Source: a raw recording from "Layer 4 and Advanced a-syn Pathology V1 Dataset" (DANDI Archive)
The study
Alpha-synuclein preformed fibrils, which seed Lewy-like aggregates, were injected into mouse primary visual cortex (V1). Neuronal calcium was then imaged in vivo, in layer 4 at 3-6 months and in a second mouse line at a later stage.

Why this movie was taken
It is one of many recordings made to follow V1 activity after injection; nobody chose it for what it shows. It is a visual stimulation run (labelled DG, read as drifting gratings) in live Scnn1a-Cre:GCaMP8s mouse 1998, 6 months after injection; whether fibrils or control is not stated. Two-photon imaging shows GCaMP8s, targeted mainly to layer 4 excitatory neurons; it brightens when they fire and does not label aggregates. Left: fluorescence, fixed contrast. Right: same field, dF/F above each pixel's 30th percentile in this clip, 0% (black) to +125% (white); fine speckle is noise and embossed edges are tissue motion. Raw rate 10 Hz; 4 raw frames averaged, so 0.4 s a frame, 150 frames, 0-59.6 s, cut from raw frames 858-1457 of 1500. Frames were rigidly aligned (largest shift 4 px), downsized and smoothed. Brief events are blurred by averaging. Stimulus times and spatial scale are not recorded; the view may be rotated or mirrored.

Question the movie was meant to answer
Which labelled neurons, if any, change in calcium during the visual stimulation run, when, and how are any changes distributed across the field?

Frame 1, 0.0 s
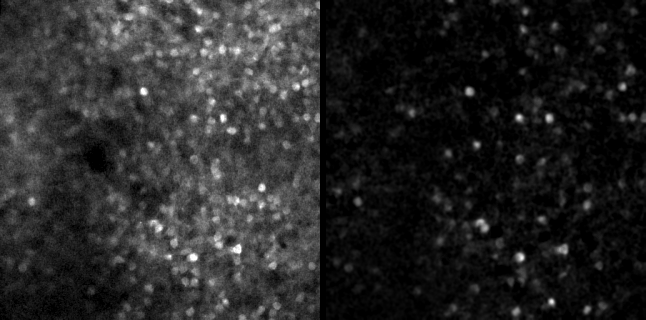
Layer 4 excitatory neurons in V1 receive visual input from the thalamus, combine it with input from neighbouring cortical cells, and pass it mainly to layer 2/3. When one fires, calcium enters through voltage-gated channels and binds GCaMP8s, so its soma brightens quickly and then fades as calcium is cleared. In mouse V1, nearby neurons often prefer different orientations, so a drifting grating typically recruits a scattered subset rather than a patch. The run asks which cells respond here, six months after an injection that may or may not have contained fibrils; GCaMP reports activity, not aggregates.

The network is already active as the clip opens, well into the run. A few dozen scattered somata stand above their own baselines, several strongly, including two near each other in the close-up, while most labelled neighbours stay near theirs. That pattern fits sparse, cell-by-cell firing, but without stimulus times it could be evoked or spontaneous. Labelled somata crowd one side of the field and thin out around a dark gap, probably a blood vessel with its shadow. Uneven expression or a tilted imaging plane could explain the sparse side, so it is not evidence of cell loss.

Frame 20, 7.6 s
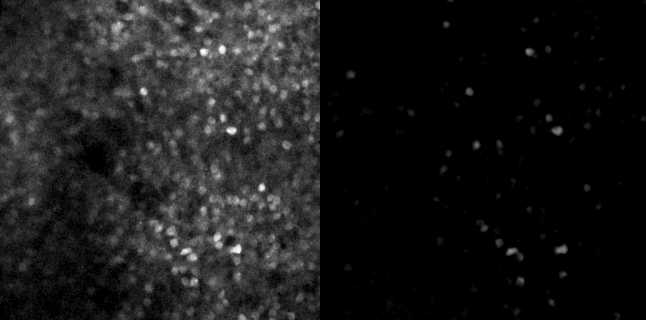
Activity passes between different, partly overlapping sets of layer 4 neurons rather than rising and falling as one. By 1.2 s, roughly eight somata in the densely labelled region brighten together against a modest rise in diffuse signal, probably from nearby dendrites and axons. Most fade over the next few seconds, as expected when firing slows and calcium is cleared. One of them stays high and is among the brightest at 4.0 and 5.2 s, while a neuron a little farther off joins it at 4.0 s, then declines. By 6.4-7.6 s other cells, well away from that group, have come up.

The local co-activation could reflect shared thalamic input or recurrent excitation; without stimulus times, a grating response remains a guess. The diffuse signal is much lower at 3.2, 5.2 and 7.6 s, returning between. It changes by a similar fraction in densely and sparsely labelled tissue while the fine structure of the tissue stays the same, so a focal shift does not explain it. A shared rise and fall of calcium in dendrites and axons does, as in other V1 imaging where this signal is coherent over at least 200 micrometres (PMC5519560).

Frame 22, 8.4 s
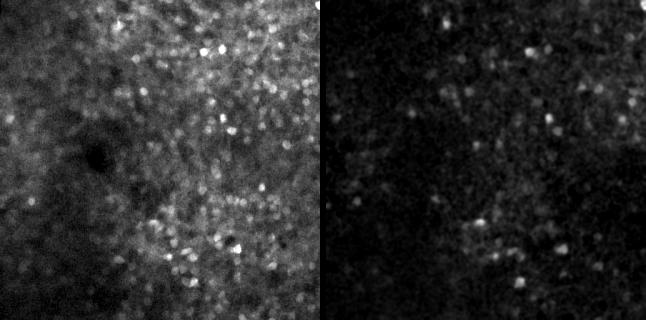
Layer 4 activity picks up again, first weakly at 8.0 s and then more widely by 8.4 s, with a changed set of neurons leading. About twenty somata start to rise together at 8.4 s, the sharpest recruitment so far. Diffuse GCaMP signal rises with them across much of the field, as it would if many dendrites and axons took up calcium together under renewed thalamic or recurrent drive. Several somata near the edge of the densely labelled region join, and one in the cluster on the far side becomes among the strongest.

The response is not uniform: in one adjacent pair, one neuron brightens while its neighbour fades, which separate firing and calcium clearance in each cell would explain. The tissue's fine structure does not change over the same 0.8 s, so the turnover is activity rather than refocusing. So abrupt and widespread a start suggests a common input arriving at one moment, perhaps a new grating, but the diffuse rise alone cannot show that.

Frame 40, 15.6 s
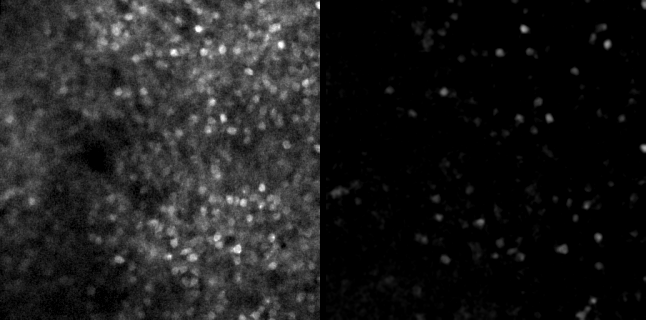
Layer 4 activity winds down and then restarts with a largely different set of neurons. The group leading at 8.4-9.6 s weakens, including the cells in the far-side cluster, and by 12.0 s few somata stand out. From 12.4 s, 4 s after the previous start, more than a dozen scattered neurons brighten together and are strong by 13.2 s, two of them very strongly and both nearly silent just before. The tissue looks structurally the same throughout, so this turnover is firing rather than refocusing.

Most of the new group dims through 14.4 and 15.6 s. GCaMP8s usually decays in under a second after a brief burst, so the cells still bright at 14.4 s probably kept firing at a falling rate. One central neuron takes part in both episodes, weakening between them, as a broadly tuned or spontaneously active cell might. A switch to another grating direction would recruit a scattered new set like this, but that is a guess. Diffuse signal surges briefly at 15.2 s and collapses at 15.6 s, a field-wide change in dendritic and axonal calcium that most somata do not share.

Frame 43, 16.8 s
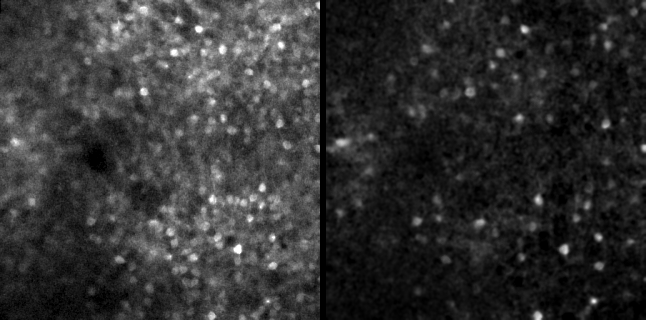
Layer 4 activity turns over again, with calcium rising in a new scattered set of neurons as part of the previous set fades. The turnover starts at 16.4 s, again about 4 s after the last one, so recruitment at 8.4, 12.4 and 16.4 s is beginning to look paced. The clearest newcomer is a neuron at the sparsely labelled edge, beyond the vessel-like gap. It first rises at 16.4 s and is strong by 16.8 s, together with a patch of diffuse signal around it that could be active dendrites and axons. Several somata in the dense region also come up, mostly between 16.4 and 16.8 s, while a few, including one near the densely labelled border, stay bright throughout and probably keep firing.

In one neighbouring pair, one neuron dims steadily as the other brightens, as separate firing would produce. Some somata look like rings by 16.8 s, because nuclei largely exclude GCaMP and the surrounding signal has risen; the tissue's fine structure is unchanged, so refocusing need not be invoked. A regular pace would fit gratings shown in sequence, but an internal rhythm is not excluded.

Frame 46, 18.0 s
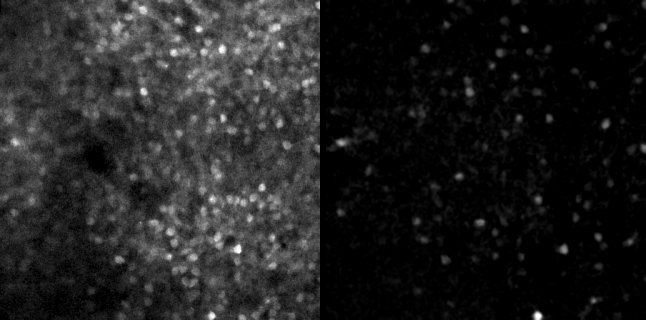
Layer 4 population activity subsides while a handful of neurons keep firing or start to fire. Diffuse GCaMP signal falls first across the far part of the densely labelled region by 17.2 s and almost everywhere by 18.0 s, as expected if many dendrites and axons clear calcium after a shared burst of input. The sparse-side neuron and the brightest cell of the previous set weaken but stay above baseline for more than a second, probably because they continue firing rather than because GCaMP8s is slow.

Against this decline, one neuron near the middle of the field climbs from faint at 16.8 s to clear by 17.6 s and holds, another in the dense region appears by 17.6 s, and one at the field's border strengthens further. These opposite trends suggest cell-specific drive. The tissue's fine structure does not change during the second, so the diffuse drop is a loss of calcium signal rather than a loss of focus.

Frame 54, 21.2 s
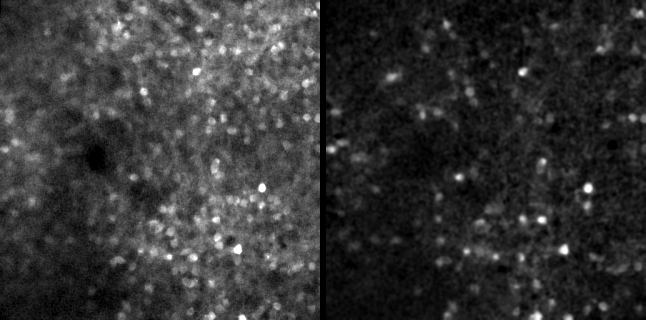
Layer 4 falls quiet and then enters a new, sustained episode. Through 19.2 s most neurons sit near baseline as calcium clears. At 19.6 s, some twenty scattered somata start to rise together, mainly on the near side of the densely labelled region. The brightest cell of an earlier set fires again, and a neuron that had been faint becomes nearly as strong by 20.0 s, while its immediate neighbour rises less. Others join later: one soma in this group and another in the far part of the dense region are strong only by 20.8 s.

The main cells stay bright to 21.2 s, too long for one brief burst with GCaMP8s, so they probably keep firing. Diffuse signal dips at 20.0 s while the leading somata still climb, so background alone does not explain them. This is the fourth abrupt start in a row spaced by about 4 s (8.4, 12.4, 16.4 and 19.6 s), each with a changed set of cells. Gratings presented on a fixed cycle would do this, and another run from the same mouse shows a field-wide 4.0 s cycle, so a visual response is now the likelier reading, though stimulus times are missing. The tissue barely moves, so an obvious body movement is not seen at this start.

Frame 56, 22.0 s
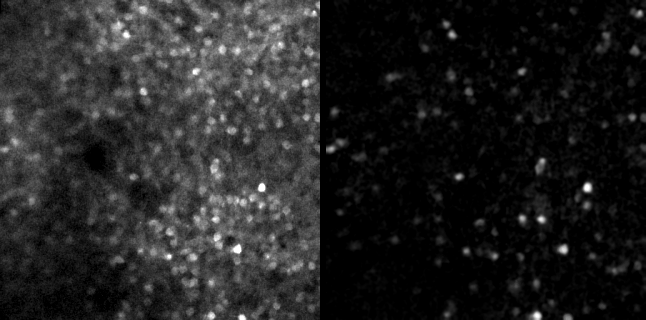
The episode begins to wind down, but unevenly: layer 4 loses its diffuse calcium signal while the leading somata largely hold theirs. Diffuse GCaMP signal eases by 21.6 s and falls across the field by 22.0 s, probably as dendrites and axons clear calcium after shared input weakens. The tissue's fine structure is unchanged, so defocus does not account for the fall.

The brightest near-side neuron remains near the display limit, which could hide a modest decline, and the neighbouring pair also persists, so these cells probably keep firing. In contrast, the bright neuron in the far part of the dense region fades steadily. Another soma near that region's far border comes up by 21.6 s and stays up as the background drops, so a shared signal cannot explain its rise. Some of the slight dimming in other somata may simply be lost background from surrounding processes. Cell-specific drive fits this staggered ending, but without stimulus times it cannot be called a grating offset.

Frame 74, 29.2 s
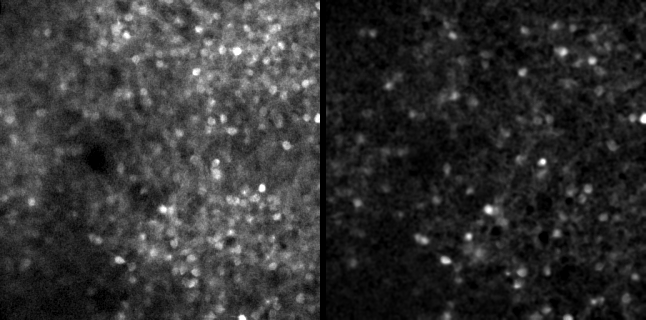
Layer 4 finishes the old episode, then restarts twice more on the same pace, at 24.0 and 28.4 s, each time with a changed group. The near-side pair dims first, by 23.2 s, and the other leading soma there by 24.4 s. The brightest near-side neuron sags by 23.6 s, rises again with the 24.0 s restart to a second peak near 24.8 s, and only then declines to 28.0 s; it probably took part in two episodes rather than firing on through one. At 24.0-24.4 s a neuron at the densely labelled border and one of two touching central somata come up, and a different neuron peaks near 26.8 s, outside the common start.

Diffuse signal is nearly absent at 23.6 and 27.6 s. At 28.4-29.2 s the border neuron and the same central soma fire again, joined by a previously quiet neuron beside the sparsely labelled zone and others at the near-side edge. The central soma's neighbour stays weaker, arguing for cell-specific drive. Cells recurring in successive episodes could have overlapping grating preferences. Diffuse signal surges at 24.4 and 29.2 s with the somata, probably from dendrites and axons, and the tissue's structure stays constant.

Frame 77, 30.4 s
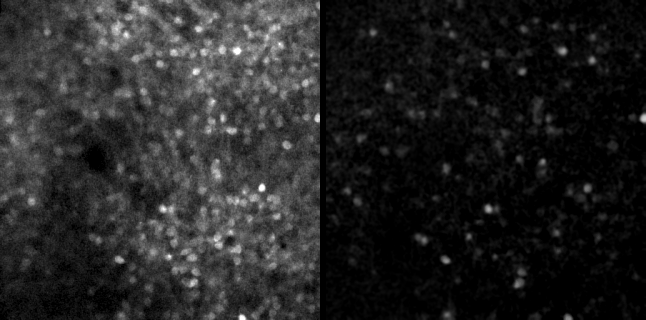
Layer 4 winds down the new episode within about a second. Diffuse GCaMP signal falls in steps through 30.4 s, as expected if dendrites and axons clear calcium after shared drive weakens. The neuron beside the sparsely labelled zone and the leading central soma dim gradually rather than vanish, so their firing probably tapers; lost background from surrounding processes could account for part of the drop. The border neuron stays near the display limit, which could hide a modest decline.

The cells do not end together. A soma near the central pair brightens at 29.6 s and then fades, while another in the dense region strengthens slightly at 29.6 s, holds through 30.0 s and outlasts most neighbours. In a touching pair farther off, the initially weaker cell becomes the brighter by 30.4 s. The tissue's structure stays constant through these changes, so they favour cell-specific firing over a shift of focus. A grating offset remains a guess.

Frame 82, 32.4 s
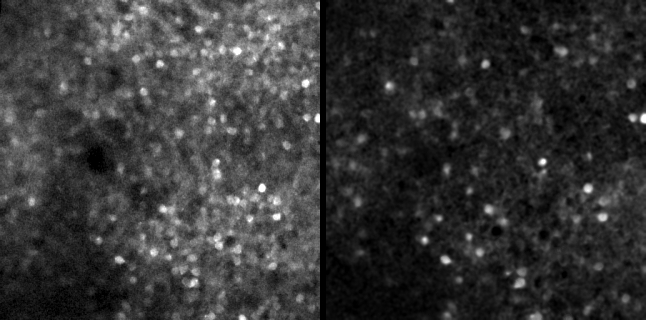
Layer 4 falls into a near-silent trough, then restarts abruptly across the field. Through 31.2-31.6 s, most somata return close to baseline and diffuse GCaMP signal nearly disappears, as expected when shared drive wanes and calcium is cleared; the border neuron dims but stays elevated, so it probably keeps firing. At 31.6 s, one of the two touching central somata already rises slightly. By 32.0 s it is strong, diffuse signal rises, and some twenty-five scattered neurons join, including the border neuron's neighbour and the brightest near-side cell. Another near-side soma becomes strong only by 32.4 s.

This is the seventh start in a row about 4 s apart since 8.4 s, so renewed thalamic drive from a repeating visual stimulus, amplified by recurrent excitation, is the likeliest cause, though stimulus times are not recorded. A few soma-sized dark discs persist within the rising diffuse signal. The most distinct are neurons that fired strongly in the first seconds and are now at their lowest, so they mark cells silent while processes around them take up calcium. The tissue's structure is unchanged, so refocusing is an unlikely explanation.

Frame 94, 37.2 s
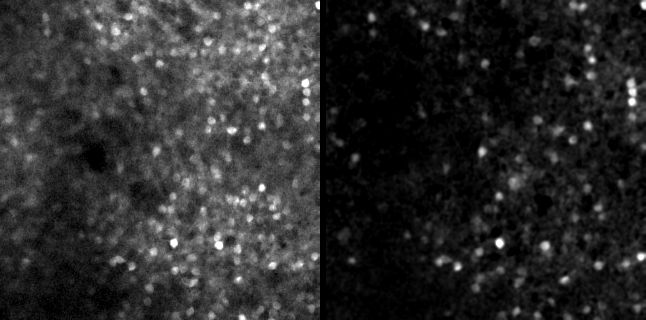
Layer 4 hands activity from the set that led the restart to a largely different set, but from 34.4 s the tissue also moves. At 33.2 s, a near-side neuron joins the first group, while another already active there strengthens. The central pair fades by 34.0 s and most of the remaining leaders weaken by 34.8 s, as expected when firing slows and calcium clears.

Diffuse GCaMP signal falls by 34.0 s, then jumps at 34.4 s to its highest so far, just as fine structure begins to jitter and to differ from what was imaged before. The mouse probably moved or became aroused; running shifts the brain by microns in depth and raises V1 activity in other mice (PMC7318612). By 35.6 s one dense-region neuron reaches the display limit and stays strong through 37.2 s, probably by sustained firing. By 37.2 s diffuse signal has dropped on the sparse side while several adjacent border neurons brighten, so shared background cannot explain their rise.

Recruitment is now spread over 34.8-36 s and no longer keeps the 4 s pace. Dark discs multiply in the dense region; some may be silenced cells, others displaced somata. The new set is therefore part activity and probably part a new depth.

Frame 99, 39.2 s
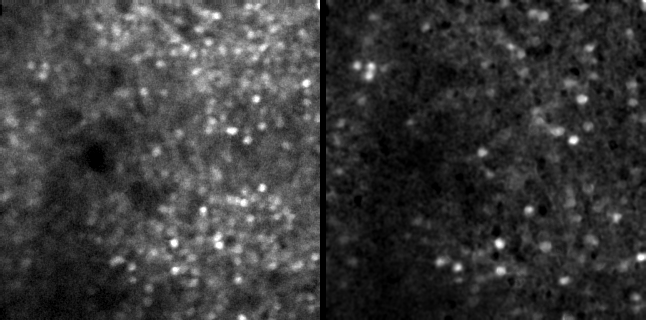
Layer 4 passes activity on cell by cell while diffuse calcium returns across the field, in tissue that is still moving. The adjacent border neurons hold to 37.6 s, then fade together by 38.4 s, as expected if shared drive ends and calcium clears. A near-side neuron comes up at 37.6 s, is strong by 38.0 s and weakens by 39.2 s, while the leading neuron below it stays bright, probably through sustained firing.

Diffuse GCaMP signal rises from 38.0 s, even as the border cells dim. In the dense region one soma peaks at 38.8 s; a nearby one keeps climbing and is brightest at 39.2 s, when its neighbour has dimmed. A small sparse-side cluster, faint at 38.8 s, becomes strong together by 39.2 s, perhaps through common input.

Fine structure shifts locally from frame to frame and smears at 39.2 s, so changes of depth or position probably exaggerate the fastest turnovers, such as a dense-region neuron that nearly disappears within 0.4 s, and could add to the cluster's sudden appearance. Arousal with movement is as good an explanation for the broad rise as a grating switch.

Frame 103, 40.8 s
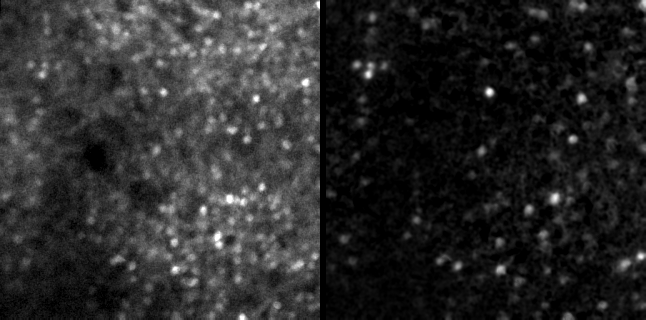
Layer 4 quiets as a population while a few neurons start or keep firing. Diffuse GCaMP signal falls in steps from 39.2 s and is low by 40.8 s, as expected if shared input wanes and dendrites and axons clear calcium. Against this decline, a neuron faint at 39.2 s is strong by 39.6-40.4 s and eases only slightly by 40.8 s. Another in the dense region is faint at 40.0 s but bright by 40.4 s and still up at 40.8 s.

Earlier leaders end at different times: one near-side neuron fades by 40.0 s, whereas the soma brightest at 39.2 s holds until 40.0 s and then tapers. The sparse-side cluster gains a fourth member by 39.6-40.0 s and stays elevated as it dims; because it remains bright in frames that are sharp as well as blurred, its co-activation is real and common input is plausible. The tissue is sharp at 40.0-40.4 s but smears again at 40.8 s, so small dips at that moment mean little. The late starters look cell-specific; whether they are grating-driven, linked to the movement or spontaneous is unknown.

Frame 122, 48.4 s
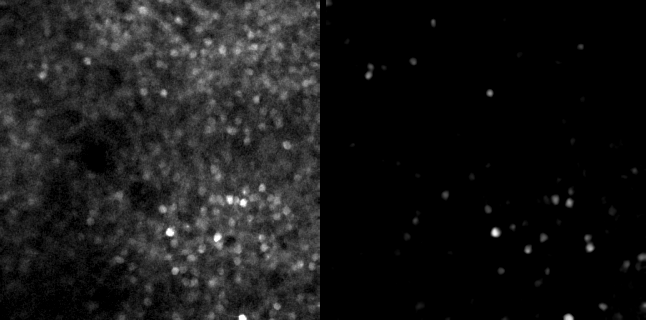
Layer 4 moves from one set of persistent neurons to another while diffuse calcium comes and goes. The late starter at the upper edge of the sparse zone stays strong through 44.8 s and is weaker by 46.0 s, so it probably fires for several seconds rather than in one burst. The sparse-side cluster, seen together until 43.2 s, shrinks to mainly two cells by 46.0 s, so its members do not share all their drive.

In the dense region, the leading soma nearly fades by 46.0 s, its close neighbour becomes strong by 47.2 s, and both are active at 48.4 s. A near-side neuron, weak at 46.0 s, climbs to the brightest by 48.4 s, even as diffuse signal that had risen around it at 47.2 s vanishes. That opposite trend favours its own firing.

Movement stops by 42.0 s, apart from a smear at 45.2-45.6 s, but the tissue does not return to its structure before 34 s, so the plane has probably settled at a slightly different depth. Many neurons bright earlier sink below their usual level between 40 and 48 s; loss from the plane and loss of firing cannot be separated. The field-wide diffuse losses at 43.2 and 48.4 s occur in stable, sharp tissue and are therefore calcium changes. A grating link remains a guess.

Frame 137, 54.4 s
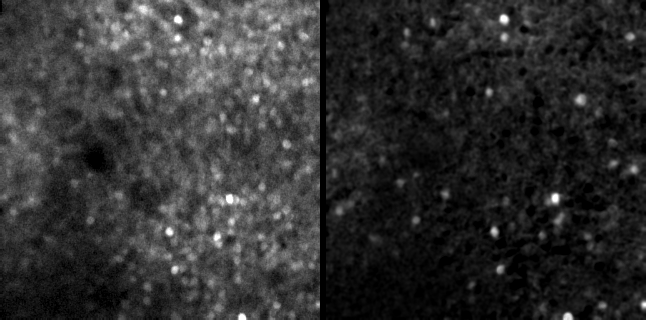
Layer 4 recruits new persistent neurons, and diffuse calcium then builds across the field. A far-side neuron, silent at 48.4 s, reaches the display limit by 49.6 s. Branch-like signal beside it, probably calcium in its dendrites, mostly fades by 51.2 s while the soma stays bright to 54.4 s, so it probably keeps firing. A neighbour joins weakly by 50.4 s.

On the near side, one of two close neurons fades by 50.4 s; the other holds, then surges by 52.4 s. A nearby cell fires twice, near 49.2 and 52.4 s, and fades by 53.6 s, as another comes up. The brightest neuron at 48.4 s sags around 51-52 s and recovers by 54.4 s.

Diffuse GCaMP signal nearly vanishes at 51.2 s, then climbs to 54.4 s, when a previously quiet dense-region neuron appears. Many of the dark soma-sized discs seen then are neurons that were bright earlier in the run and have stayed below that level since about 50 s; they do not share the rise, either because they are silent or because they have left the plane. The field smears at 54.4 s, so movement-related arousal may contribute to the rise; a grating response remains a guess.

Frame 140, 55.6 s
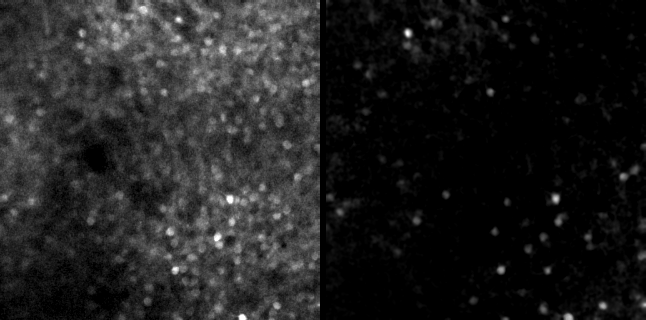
Layer 4 drops out of its broad calcium rise within about a second, while a smaller, partly new set of neurons takes over. Diffuse GCaMP signal is still high at 54.8 s, falls sharply by 55.2 s and nearly disappears by 55.6 s, as expected if shared drive ends and processes clear calcium. The dense-region neuron that had just appeared fades with it, as does the strongest border neuron, whereas the leading near-side cells stay up and probably keep firing.

Against this decline, a neuron at the far edge of the dense region more than doubles by 55.2 s to become one of the brightest and holds, its neighbour rising less. In a close pair at the dense region's border, one cell strengthens as the other dims, which favours cell-specific drive.

Tissue smears at 54.8 s, the clearest movement of the clip, and extra dark discs there are displaced somata. The earlier discs only lose their bright surround: those neurons remain below their usual level through 55.6 s, as silent cells or cells outside the plane would. The sharp diffuse fall coincides with the end of the movement, so arousal linked to it may have driven the rise, with motion inflating it; a grating change remains a guess.

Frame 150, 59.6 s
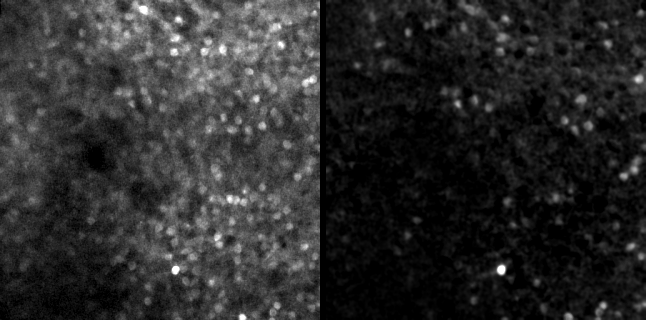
Layer 4 rebuilds activity from a near-quiet state, ending the clip with another changed set of neurons. A far-side neuron comes up strongly by 56.8 s with branch-like signal around it, probably calcium in its dendrites, before the diffuse rise; it stays bright to 58.8 s, then weakens. Diffuse GCaMP signal returns by 57.6 s and builds to 59.6 s, mainly in the dense region. Several border neurons flare at 57.6 s, hold to about 58.4 s and decline over the next second without returning to baseline.

One near-side neuron dips, then climbs to the display limit as another nearby loses its lead, favouring cell-specific drive. In the dense region, a few neighbours appear weakly by 57.6 s, and more join by 59.6 s, perhaps through shared input. Because the tissue shifts again at 59.6 s, movement may exaggerate that last step.

Across the clip, scattered neurons change in overlapping, multi-second episodes. Until 34 s these began about every 4 s, as a repeating visual stimulus would make them; after the tissue moved, no such pace is clear. Without stimulus times none can be tied to a particular grating, or to pathology.

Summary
Layer 4 excitatory neurons combine thalamic input with recurrent input from neighbours; when they fire, calcium enters and GCaMP8s brightens. Here, scattered neurons took turns in overlapping episodes, already under way at 0 s. From 8.4 s the population restarted about every 4 s, at 8.4, 12.4, 16.4, 19.6, 24.0, 28.4 and 32.0 s, each time with a changed set of cells and a field-wide rise in diffuse signal, probably from dendrites and axons. The tissue was stable throughout, so these are calcium changes. From 34.4 s the tissue moved, diffuse signal reached its highest level, and the 4 s pace was lost. Movement stopped by 42 s, but the imaged structure stayed slightly different, probably a small lasting change of depth. A sparse-side cluster brightened together by 39.2 s, late-starting neurons persisted for seconds, and brief movements recurred at 45.2 and 54.8 s. Activity was rebuilding at 59.6 s.

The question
The movie answers most of it. Many scattered neurons change in calcium, over two hundred by at least half of their own baseline at some time, both in the dense region and on the sparse side. Responses are intermixed, with a few local groups. When they start is not random: before 34 s, 78% of clear somatic rises began within the same 1.6 s of a 4 s cycle (40% of the time). The field-wide signal also cycles at about 4 s in another run from this mouse and in two of three other mice checked, so a repeating stimulus is the likeliest cause. This is inference: stimulus times are not stored, so no episode can be tied to a grating direction. The strongest single evidence is 12.0-13.2 s, when previously quiet neurons brightened in unmoving tissue. Turnover after 34.4 s is less secure because depth changed too. One recording of unstated treatment says nothing about pathology.

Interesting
1. The 4 s pace disappears when the tissue moves at 34.4 s. Arousal or running may have overridden stimulus-paced activity, or a new depth and blur may hide it. I am confident of the pace before 34 s, moderately of a stimulus cause, and unsure why it stops. Aligning with stimulus, running and pupil records, with a static marker to track depth, would test this.

2. Some neurons stayed bright for seconds, including a late starter from about 39.6 to 44.8 s, partly in stable tissue. GCaMP8s normally decays faster, so sustained firing is likely; impaired calcium clearance is possible but speculative. Other apparent persistence was repeated firing: one near-side neuron peaked near 20.4 s and again near 24.8 s. Simultaneous electrical recording, and decay after isolated spikes in fibril and control mice, would separate these.

3. Neurons in the sparse-side cluster came up together by 39.2 s, but fewer stayed active by 46.0 s. They may share input while differing in tuning or excitability. Their rise coincided with movement, so confidence is moderate for one co-activation and low for a stable ensemble. Repeated gratings, with trial-by-trial correlations after neuropil subtraction, would test it.

